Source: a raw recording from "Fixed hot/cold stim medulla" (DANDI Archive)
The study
The authors image calcium by two-photon microscopy in live larval zebrafish while the water flowing past is warmed and cooled, to ask how medulla (hindbrain) neurons represent hot and cold.

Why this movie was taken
It is one of many planes, each recorded during its own run of the same roughly 18 min sequence; it was not chosen for what it shows. Fish 94, 5 days post fertilisation, nac -/-; Elavl3-H2B:GCaMP6s; plane index 8, aimed at the medulla but possibly including neighbouring regions. The indicator is in neuronal nuclei: each small spot is a nucleus, brighter when its neuron is active. One grey panel, 0.893 µm pixels, 171 frames, 0-1068 s, each a 6.3 s average, so faster events are blurred. Approximate water temperature: 24.7 °C to 31 s; cooled to 19.4 by 81 s; 24.8 from 109 to 139 s; warmed to 29.9 by 165 s, 28.7 at 198 s, 33.0 at 229 s; 31.2 at 324 s; cooled to 19.4 by 416 s, 18.4 at 501 s; 24.5 by 544 s; warmed from 630 s to 31.4 by 663 s, held to 735 s; 25.7 by 811 s; cooled from 872 s to 19.0 by 927 s; warmed from 973 s to 27.8 by 1011 s; 25.4 at 1053 s; 28.4 at the end. Fixed contrast, light smoothing; motion and bleaching uncorrected; focus may drift; orientation may be rotated or mirrored.

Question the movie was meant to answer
Does the brightness of nuclei in this plane change with water temperature, and if so which nuclei, where and when?

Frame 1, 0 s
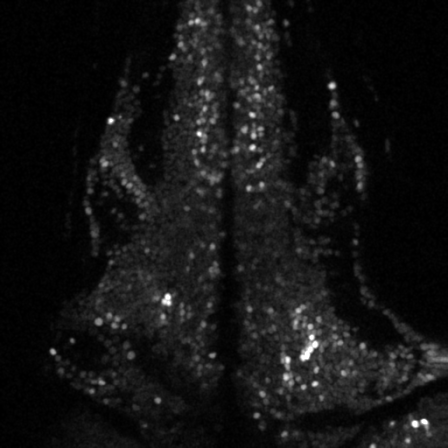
This plane cuts horizontally through the brain of a living 5-day zebrafish larva, with paired columns of neurons either side of a dark midline. The narrow end is probably caudal medulla. The broad end is probably rostral hindbrain, with midbrain perhaps beyond the dark cleft at its edge. The strands and clusters of nuclei flanking the brain may include cranial ganglia or tissue around the ear, but I cannot assign them firmly.

From other work, trigeminal and brainstem circuits carry water temperature in zebrafish. Their primary neurons for mild warmth or cold hold their response for at least tens of seconds, and sensitivity to change is computed further on; how fish sense cold is unknown, since they lack the mammalian cold channel TRPM8 [PMC11105118]. When a neuron fires, calcium entering through voltage-gated channels reaches the nucleus, where H2B:GCaMP6s brightens and then fades over seconds. Cooling and warming will test which neurons are driven by cold, heat or their transitions.

At about 24.7 °C, before any stimulus, most neurons look dim, consistent with low firing. Bright nuclei are sparse: a short chain and neighbouring cells in one half of the broad region, a tight cluster in the other, and scattered cells along the caudal columns. These may be spontaneously active neurons or responses to scan onset, but strong indicator expression would look the same. The left-right mismatch probably reflects a tilted plane: the sparser half, with its dark oval ringed by nuclei, resembles both halves of one neighbouring plane of this fish, perhaps near the cerebellum, while the dense half resembles a plane on the other side. Only change over time can separate activity from expression.

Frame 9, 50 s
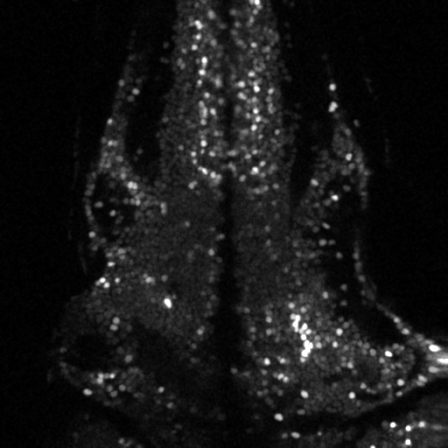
Caudal medulla neurons on both sides of the midline probably become more active as the water starts to cool. The brightest nuclei there rise by about a half between 31 s, when the water was still about 24.7 °C, and 44–50 s, while the flanking cells hold nearly the same layer and the intervening middle hindbrain stays dim. Cold-driven sensory input reaching these columns would explain it, whether the neurons signal falling temperature or cold itself. Ongoing activity is a real rival: at constant temperature the same columns dimmed by about a quarter between 25 and 31 s, and at 13 s they were already most of the way to their 50 s brightness. This is also only the first cooling.

The bright chain in the rostral hindbrain also strengthens after 31 s, but it was already bright and fluctuating beforehand, so it cannot yet be called cold-responsive. Its persistence fits ongoing firing or strong indicator expression.

Most of the larger rearrangement since 0 s, including the different nuclei now visible in the flanking clusters, was in place by 19–25 s. It precedes cooling and probably reflects the focus settling onto different cells, so 25–31 s is the fairer baseline.

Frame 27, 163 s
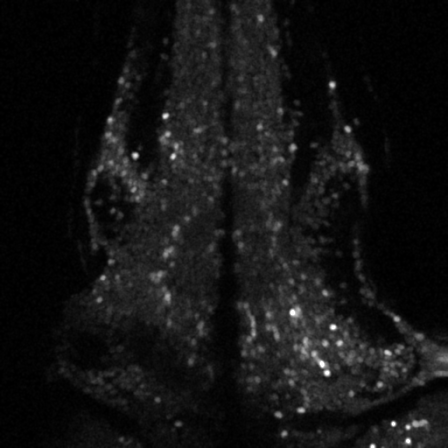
Cooling probably recruits lateral rostral hindbrain neurons as well as the caudal columns. Scattered nuclei in both lateral regions brighten from about 50 s and are strongest at 75–82 s, as the water reaches its 19.4 °C minimum; by 94–107 s they have faded with rewarming. This fits cold or falling-temperature drive ending, with indicator decay lagging behind.

The caudal neurons also dim with rewarming, losing about 40% of their brightness by 94 s. On one side they then recover almost fully by 126–138 s, near 25 °C, and on the other only slightly, so cold alone does not explain them; ongoing firing or swim-related drive remains possible. They fade again by 151–157 s as warming begins, with most flanking cells still recognisable, so warming may withdraw that activity. The bright rostral chain persists through cooling and rewarming, so it does not simply track temperature. A medial group beside it is brightest at 107 s and visible again at 144 s, during or just after warming, a tentative warming candidate.

Between 157 and 163 s, near 30 °C, the brain steps to another depth. The flanking tissue changes at once, the caudal columns and chain largely vanish, and other, blurrier nuclei appear at the lateral medulla and along the middle hindbrain. Most of this abrupt switch therefore reflects which cells are in view, although heat could also contribute.

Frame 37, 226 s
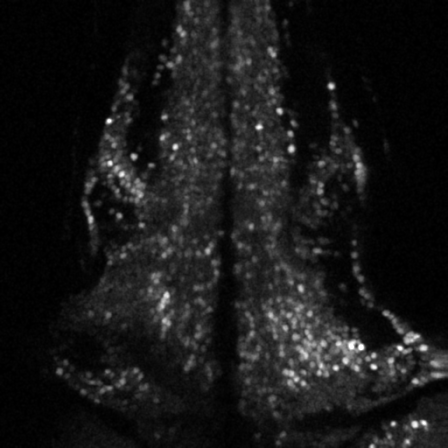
Heat probably recruits a larger population of rostral hindbrain neurons, mainly in the half where many nuclei are visible. Only scattered nuclei were bright at 163 s. Many more brighten at 176–182 s, just after the first warming peak, ease by 195–207 s as the water slips to about 28.7 °C and starts to rise again, then strengthen from 214 s towards 33 °C. This repeat fits heat-driven or warming-driven input, with slow nuclear calcium adding lag, but recurring swim-related drive could look similar. The depth is still settling until about 182 s, so the first rise is partly new cells coming into view; the easing at 195 s, after the layer steadies, is better evidence of changed firing.

By 226 s activity seems to spread to lateral neurons and to the opposite rostral half. However, nuclei in the flanking clusters and outer edge also change abruptly after 214 s, so different cells have probably entered the focal plane, and this spread is weaker evidence.

Caudal medulla neurons regain only slight signal during heat and stay far below their level at 25 °C, and a rostral row of bright nuclei persists past 195 s. Because the cells in view have changed, I cannot say whether heat suppresses the caudal columns.

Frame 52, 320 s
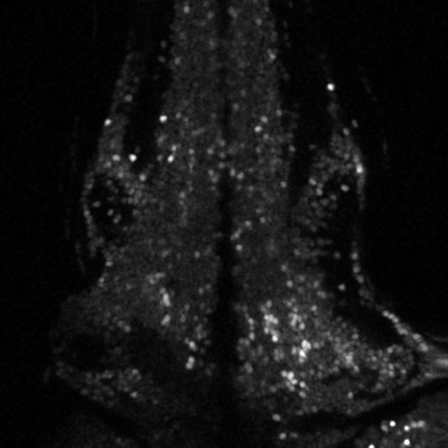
Rostral hindbrain neurons probably reach their broadest activity as the water peaks near 33 °C, then partly adapt while it stays hot. In the densely populated half, lateral nuclei are brightest at 226–251 s, and medial columns strengthen by 239 s, fitting heat or warming drive with indicator lag. The lateral group then loses about half its brightness by 276 s, although the water is still near 32 °C, as expected for a response to rising temperature or one that fades under constant heat.

By 276 s compact medial groups are the brightest left. The flanking cells drift over the same period, but gradually and only in part, so displacement probably contributes to the change without explaining all of it. I therefore cannot tell which individual cells were transient and which sustained, nor read the dimmer caudal medulla as reduced firing.

From 276 to 320 s the plane is steadier, and the same groups persist while the water stays warm, apart from a brief dip of the medial columns at 308–314 s. That could be sustained heat-driven firing, but strong indicator expression would look similar. Across the midline, the medial group beside the chain is visible again, though its return coincides with the drift. The coming cooling should separate these possibilities.

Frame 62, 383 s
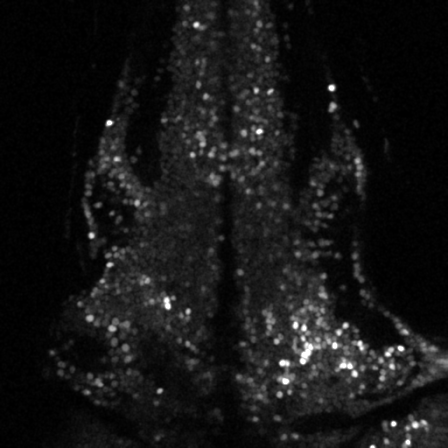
Cooling drives the lateral rostral hindbrain again, on both sides. In the densely populated half these neurons begin to brighten by 358–364 s and are more than three times brighter at 383 s than at 339 s, while the opposite half rises more slowly and the middle hindbrain stays dim. This repeats the first cooling's lateral response. If the water fell steadily, recruitment began while it was still warmer than baseline, favouring falling temperature over absolute cold.

The caudal medulla columns repeat less convincingly. Their nuclei brighten between 339 and 346 s, but only modestly, reaching about half the level of the first cooling, and the tissue there shifts in the same step. Cold drive may be present, but a layer richer in active columns coming into view could account for this rise.

In the dense half, a medial column fades between 339 and 383 s, as does the medial group beside the chain across the midline, consistent with losing heat drive. A compact central group instead persists and brightens, weakening sustained heat as its explanation.

The brain drifts slowly and steadily through the focal plane during this cooling, so flanking and edge nuclei come and go. Such gradual drift is a poor explanation for the steep, bilateral lateral rise.

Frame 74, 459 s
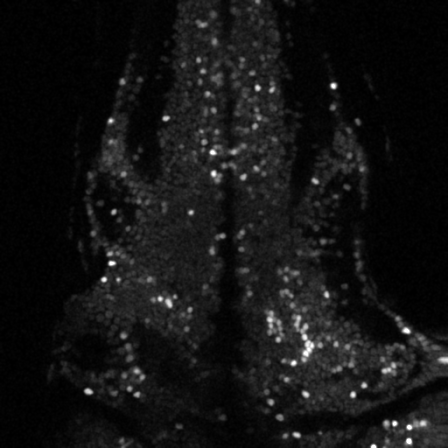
Falling temperature, more than cold itself, probably drives most of the lateral rostral hindbrain neurons. In the dense half the lateral group peaks at 389 s, while the water is still falling, and already weakens by 408 s; its outermost nuclei and the sparser half go on brightening until 415–421 s, as cooling ends. All then dim, and by 459 s most have faded to half or less although the water remains near 19 °C. In zebrafish, primary thermosensory neurons hold their response over tens of seconds and fast adaptation arises later in the circuit [PMC11105118], so this decline probably reflects hindbrain processing, with slow nuclear calcium decay stretching it out. Caudal medulla neurons weaken more partially, and scattered nuclei near the midline stay bright, so a subset may signal cold persistently.

In the dense half, the compact central group outlasts its neighbours, while a medial column strengthens from 421 s. If this is the column that faded during cooling, loss of heat drive cannot explain its behaviour; delayed cold drive or release from inhibition is possible.

The slow drift through depth continues, so it may contribute to the decline and, more plausibly, to the column's return.

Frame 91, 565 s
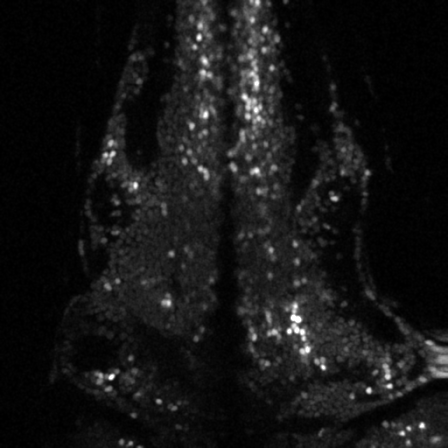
Rewarming from sustained cold silences most of this plane. Scattered caudal nuclei, the sparser half's rostral group and the dense half's medial and central columns stay active to 496–503 s near 18.4 °C, though the central column has been fading since about 450 s, then dim together from 515 s. By 528–553 s the caudal columns, rostral groups and flanking clusters are at their dimmest so far, well below their level at 25–31 s although the water returns to about 24.5 °C. Loss of tonic cold drive explains part of this, but an undershoot below the neutral level suggests that rewarming also suppresses firing, or that sustained cold leaves the network depressed. The same trough appears in separate recordings of other planes of this fish, and of another fish, so focus drift or bleaching is an unlikely main cause. It also makes fixed strong expression a poor explanation for these fading cells.

Against this decline, a small midline cluster at the caudal–middle hindbrain border, bright for most of the cold, dips at 534 s and brightens again at 547 s, perhaps with warming or its end.

Between 553 and 565 s both caudal columns become strongly bright although the water is steady. The flanking cells are partly exchanged over the same frames, so a change of depth contributes; a swim or struggle could both shift the brain and drive these neurons, but that is a guess. Neighbouring planes recorded in separate runs show no such surge, so this is not evidence for a temperature response.

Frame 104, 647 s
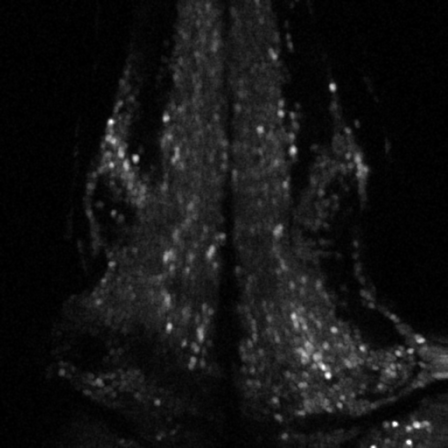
Caudal medulla neurons probably keep firing at neutral temperature. Both columns climb to a peak at 572 s and stay bright to 635 s, mostly while the water is near 25 °C, and largely the same nuclei can be followed among steady flanking cells. That persistence argues against my earlier guess that one brief swim or struggle drove them, though strong indicator expression could also keep them bright. The columns and rostral chain wax and wane together, brightest at 565–572, 591–597 and 628–635 s with dips at 578–584 and 603–622 s. Shared brain-state drive could do this, but nuclei at the lateral medulla brighten when the columns dim, so the brain is probably rocking slightly in depth.

Between 635 and 647 s, as warming begins, the tissue steps to another depth. Both columns vanish, nuclei look streaked, the flanking clusters are replaced, and bright nuclei appear along the lateral medulla and middle hindbrain. Many rostral nuclei are bright and may carry heat drive, but they cannot be matched to earlier cells. This resembles the step between 157 and 163 s, again 10–25 s after warming began, so my reading of heat recruiting new neurons there is weaker: warming itself probably displaces the brain, either by heating the tissue or its mount or by provoking a struggle.

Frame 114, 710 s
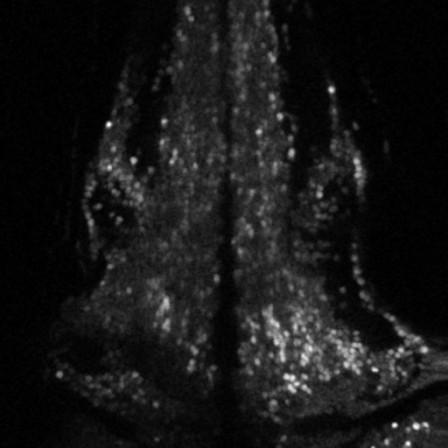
Sustained heat probably recruits rostral hindbrain neurons in stages in the dense half, but depth changes exaggerate the sequence. Medial columns and intermediate neurons are already bright by 660–666 s, as the water reaches 31.4 °C. The most lateral group is still weak at 666–678 s, then strengthens from 685 s to a maximum at 704 s, although the temperature is now constant, and eases by 710 s. Its maximum falls on a brief excursion to a different depth, when middle-hindbrain nuclei also light up, so that peak is partly new cells. Comparing 678 with 710 s, when the layers are more alike, the group is still about half as bright again. A late rise at constant temperature fits heat integrated over tens of seconds or slowly building recurrent drive, rather than warming rate alone. Slow nuclear calcium could add some lag.

The compact group near the cleft is bright at 660, 678 and 710 s but weaker at 691–704 s. The tissue is therefore probably shifting between nearby depths, so I do not read that flicker as firing.

The opposite half changes little, perhaps because the plane is tilted, and the caudal columns stay mostly modest, with no clear heat drive.

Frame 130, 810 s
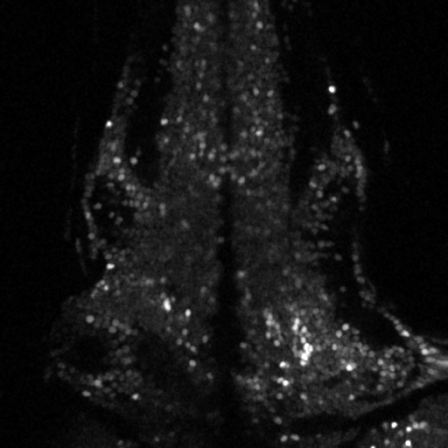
Cooling from about 31 °C towards neutral probably withdraws heat drive from the lateral rostral hindbrain neurons in the dense half. That group stays bright to 760 s, some 25 s after cooling begins, then loses about a third of its brightness by 785 s, leaving only isolated bright nuclei by 810 s. Slow indicator decay and residual warmth would explain the lag. The brain slides slowly through depth, but without a step at 760–779 s, so displacement is an unlikely sole cause of this fall.

The neighbouring intermediate column instead stays bright and looks strongest at 785–810 s, recalling the compact central group that persisted through the previous cooling. It may receive both heat and cooling input, or simply fire tonically.

Caudal columns gain only modest scattered signal by 792–798 s, without the strong bilateral recruitment of the first cooling. This slower cooling, ending near neutral, may drive them less, though other cells may be in view.

The midline cluster reappears by 779 s, now during cooling and together with the caudal columns, so my earlier link to warming looks weak.

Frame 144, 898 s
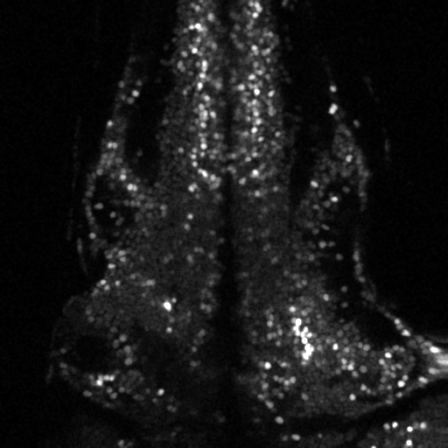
Falling temperature probably drives the caudal medulla columns again. Nuclei on both sides of the midline dim by 867 s, brighten by 886 s, soon after cooling begins at 872 s, and by 898 s are more than twice as bright as at 867 s and more numerous, while most of the middle hindbrain stays dim. If the water falls steadily, it is still only partway to 19 °C, so the early onset favours sensitivity to cooling rather than to deep cold. The same columns also rise at 829–836 s near neutral, about as high as in the previous cooling, so cooling probably adds to fluctuating ongoing activity.

Lateral rostral neurons in the dense half gain scattered bright nuclei by 886–898 s, so far less strikingly than in earlier coolings. Its intermediate column stays bright through neutral, making tonic firing or strong expression likelier than my suggested combined heat and cooling input.

Many flanking nuclei remain recognisable from 867 to 898 s, though some brighten or fade; a depth shift may contribute but poorly explains the bilateral caudal rise.

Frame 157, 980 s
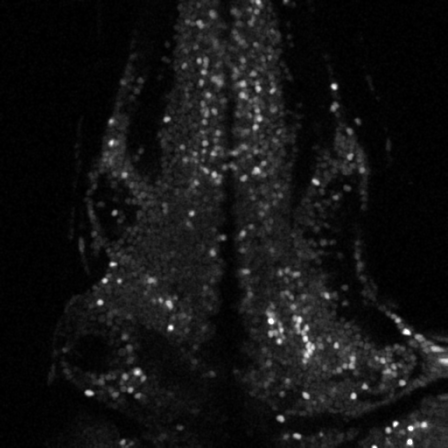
Falling temperature drives the lateral rostral neurons transiently. In the dense half, lateral nuclei brighten broadly by 911–930 s as the water nears 19 °C, remain strong at 942 s, then fade through 955–980 s, mostly before warming begins at 973 s. The opposite half's lateral margin follows a similar course. Their weak recruitment at 898 s was simply still building. As in the second cooling, the fade runs on in steady cold, which favours a circuit that adapts to constant temperature.

The dense half's medial column rises slowly through the cold and is clearest at 974–980 s. It also rose late in the second cooling, so delayed cold drive, perhaps slow integration or release from inhibition as the lateral neurons adapt, remains possible. However, the same territory was at least as bright near 25 °C at 107 s and at 591–616 s, and in both coolings the brain was drifting steadily through depth, so the column may simply come into view late.

Caudal medulla neurons weaken from their 898 s high but keep firing through the cold, consistent with a phasic response plus a tonic component. Their further dimming by 980 s may mark early loss of cold drive. The intermediate column persists throughout.

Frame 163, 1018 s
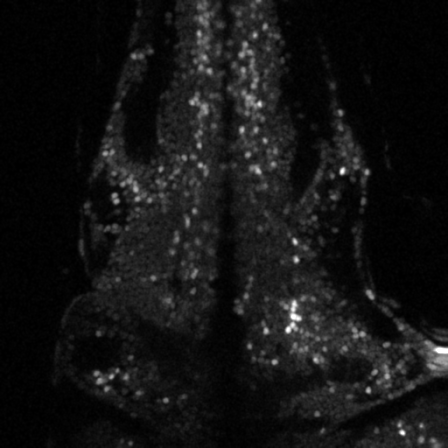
Rewarming quiets this plane again, as it did near 530 s. Both the caudal medulla columns and the dense half's medial column dim by 986 s, about 13 s after warming begins, together with the lateral rostral and flanking cells, while many flanking nuclei are still recognisable. The medial column is largely gone by 993–999 s. Loss of cold drive would explain this, and its breadth suggests suppression by warming as well. However, the intermediate column also dips at 986 s and recovers by 993–999 s, so a small depth shift may explain part of this decline.

From 993 s the brain slides progressively through the focal plane. Flanking nuclei are replaced, the midline cluster weakens, and a dark, probably nucleus-poor region opens among the lateral rostral neurons. The intermediate column, bright at 999 s, gives way to a compact group by 1011–1018 s, probably different neurons in the same territory. Bright caudal columns at 999–1018 s likewise cannot be called warming-driven. The layers passing through at 993–1005 s match those of the rewarming at 528–547 s, so rewarming from cold displaces the brain in a repeatable way, but more gradually than the steps between 157 and 163 s and between 635 and 647 s. No broad lateral heat recruitment is evident near 27.8 °C.

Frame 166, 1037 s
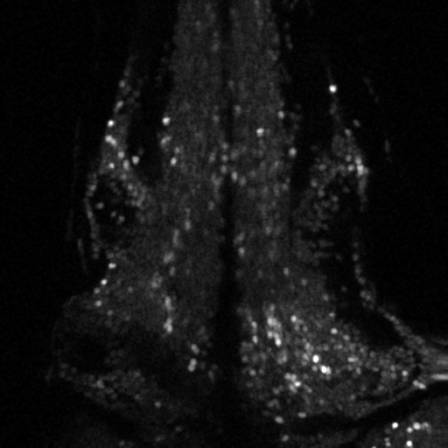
The brain slips quickly to another depth, so most changes here reflect which neurons are in view, not altered firing. Up to 1024 s the caudal medulla columns and the compact rostral group remain bright and almost unchanged. By 1030 s both have largely gone, together with a turnover of flanking nuclei, and by 1037 s many nuclei occupy the formerly dark, probably neuropil-rich region among the lateral rostral neurons. The caudal loss therefore neither shows silencing nor contradicts cooling drive.

The newly exposed layer, with bright nuclei at the lateral medulla and streaked rostral rows, resembles the view at 647 s. Two very bright rostral neurons persist from 1030 to 1037 s, but whether they are active or strongly expressing indicator cannot be told.

This is probably the same step as those between 157 and 163 s and between 635 and 647 s, now delayed until after the water has been held near 28 °C and has just begun to cool. The delay, after a start from about 19 °C, fits slow heating of the tissue or its mount better than warming onset itself; a warmth-provoked struggle remains possible. Separate recordings of another plane of this fish, and of another fish, also shift at 1030–1037 s, which supports a link to the stimulus.

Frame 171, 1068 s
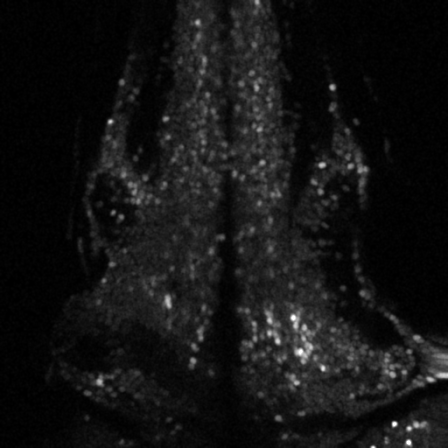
The brain probably rocks between nearby depths, carrying neurons in and out of view. By 1043 s both caudal medulla columns and the dense half's intermediate chain are bright, while flanking nuclei are replaced. Both groups fade through 1062 s, as the lateral medulla and middle hindbrain come to resemble 1037 s again, and partly return at 1068 s.

Mild cooling could add to the 1043 s caudal brightness, but the columns fade before the water reaches about 25.4 °C at 1053 s and partly recover as it rewarms, so depth explains the cycle better. The medial column stays bright throughout. The two very bright rostral neurons persist until 1062 s, one already weaker, and are much dimmer by 1068 s; reduced firing and displacement remain inseparable.

Overall, the lateral rostral neurons that brightened on both sides in all three strong coolings, then faded during maintained cold in the two long ones, are the strongest evidence for temperature-driven activity here. The caudal columns responded clearly in the first and third of these coolings but little beyond their neutral level in the second. The broad quieting on rewarming is the next best. Heat recruitment in the dense half is plausible but more exposed to displacement.

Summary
Temperature-sensing neurons probably relay cold and heat to this hindbrain plane, where firing neurons admit calcium and H2B:GCaMP6s brightens in their nuclei. Lateral rostral neurons brightened on both sides in each strong cooling, peaking at 75–82, 389–421 and 923–942 s; in the two long coolings they then faded while the water was still cold. The caudal medulla columns also brightened in the first and third coolings (44–75, 886–905 s), but in the second (346–408 s) only to a level they also reached near 25 °C. A smaller caudal subset stayed active until rewarming. Rewarming from cold then quieted most of the plane, most deeply at 528–553 s and again near 986 s. In heat, more rostral neurons in the dense half brightened, at 176–251 and 660–710 s, and the lateral group fell by about half by 276 s while it was still hot.

Temperature was not the only influence. The caudal columns were bright near 25 °C from 565 to 635 s, and the intermediate chain often persisted across temperatures. The brain also changed depth in a temperature-linked way: it stepped at 157–163, 635–647 and 1024–1043 s, after warming, and drifted slowly in between.

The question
Yes for groups of nuclei, not for single cells. The lateral rostral neurons rise as the water cools and fade during maintained cold (408–459, 942–980 s), and remain much brighter than at neutral temperature when similar layers are compared, suggesting sensitivity to falling temperature. The caudal columns pass the same comparison in the first and third coolings only. Other planes of this fish, and another fish, show similar peaks in cooling and the same quieting on rewarming. Some caudal cells remain active until rewarming (496–515, 974–986 s), suggesting tonic cold signals. Heat recruitment in the dense rostral half is plausible but weaker. The main doubt is depth: 57–69 and 861 s show similar layers, as do 647, 1037 and 1068 s, but the hot frames mostly come from other layers than the cold ones, so temperature-linked displacement mimics part of the heat pattern.

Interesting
1. Rewarming from long cold drives most of the plane below its neutral level (528–553 s), while a small midline cluster brightens again at 547 s. Warming may inhibit the hindbrain, or sustained cold may leave it depressed. Confidence is moderate for the quieting, since it recurs in other recordings, and low for the mechanism. Rewarming at different rates and after different cold durations, with inhibitory neurons silenced, would test this.

2. Lateral rostral neurons brighten at 678–710 s, after their medial neighbours, although temperature is constant. Recurrent circuits may accumulate heat drive. Confidence is low to moderate for the order, because the 704 s peak falls on a depth excursion, and low for the mechanism. Faster volumetric imaging, varied heat durations and local water thermometry would separate circuit delay from displacement, indicator or thermal lag.

3. The dense half's medial column rises late in cold, from 421 s and by 942–980 s, as lateral neurons fade. It could integrate cold slowly or escape inhibition. Confidence is low, since the same territory is equally bright near 25 °C at 107 and 591–616 s and the brain was drifting in both coolings. Imaging in volume with a temperature-insensitive nuclear reference label would distinguish these.

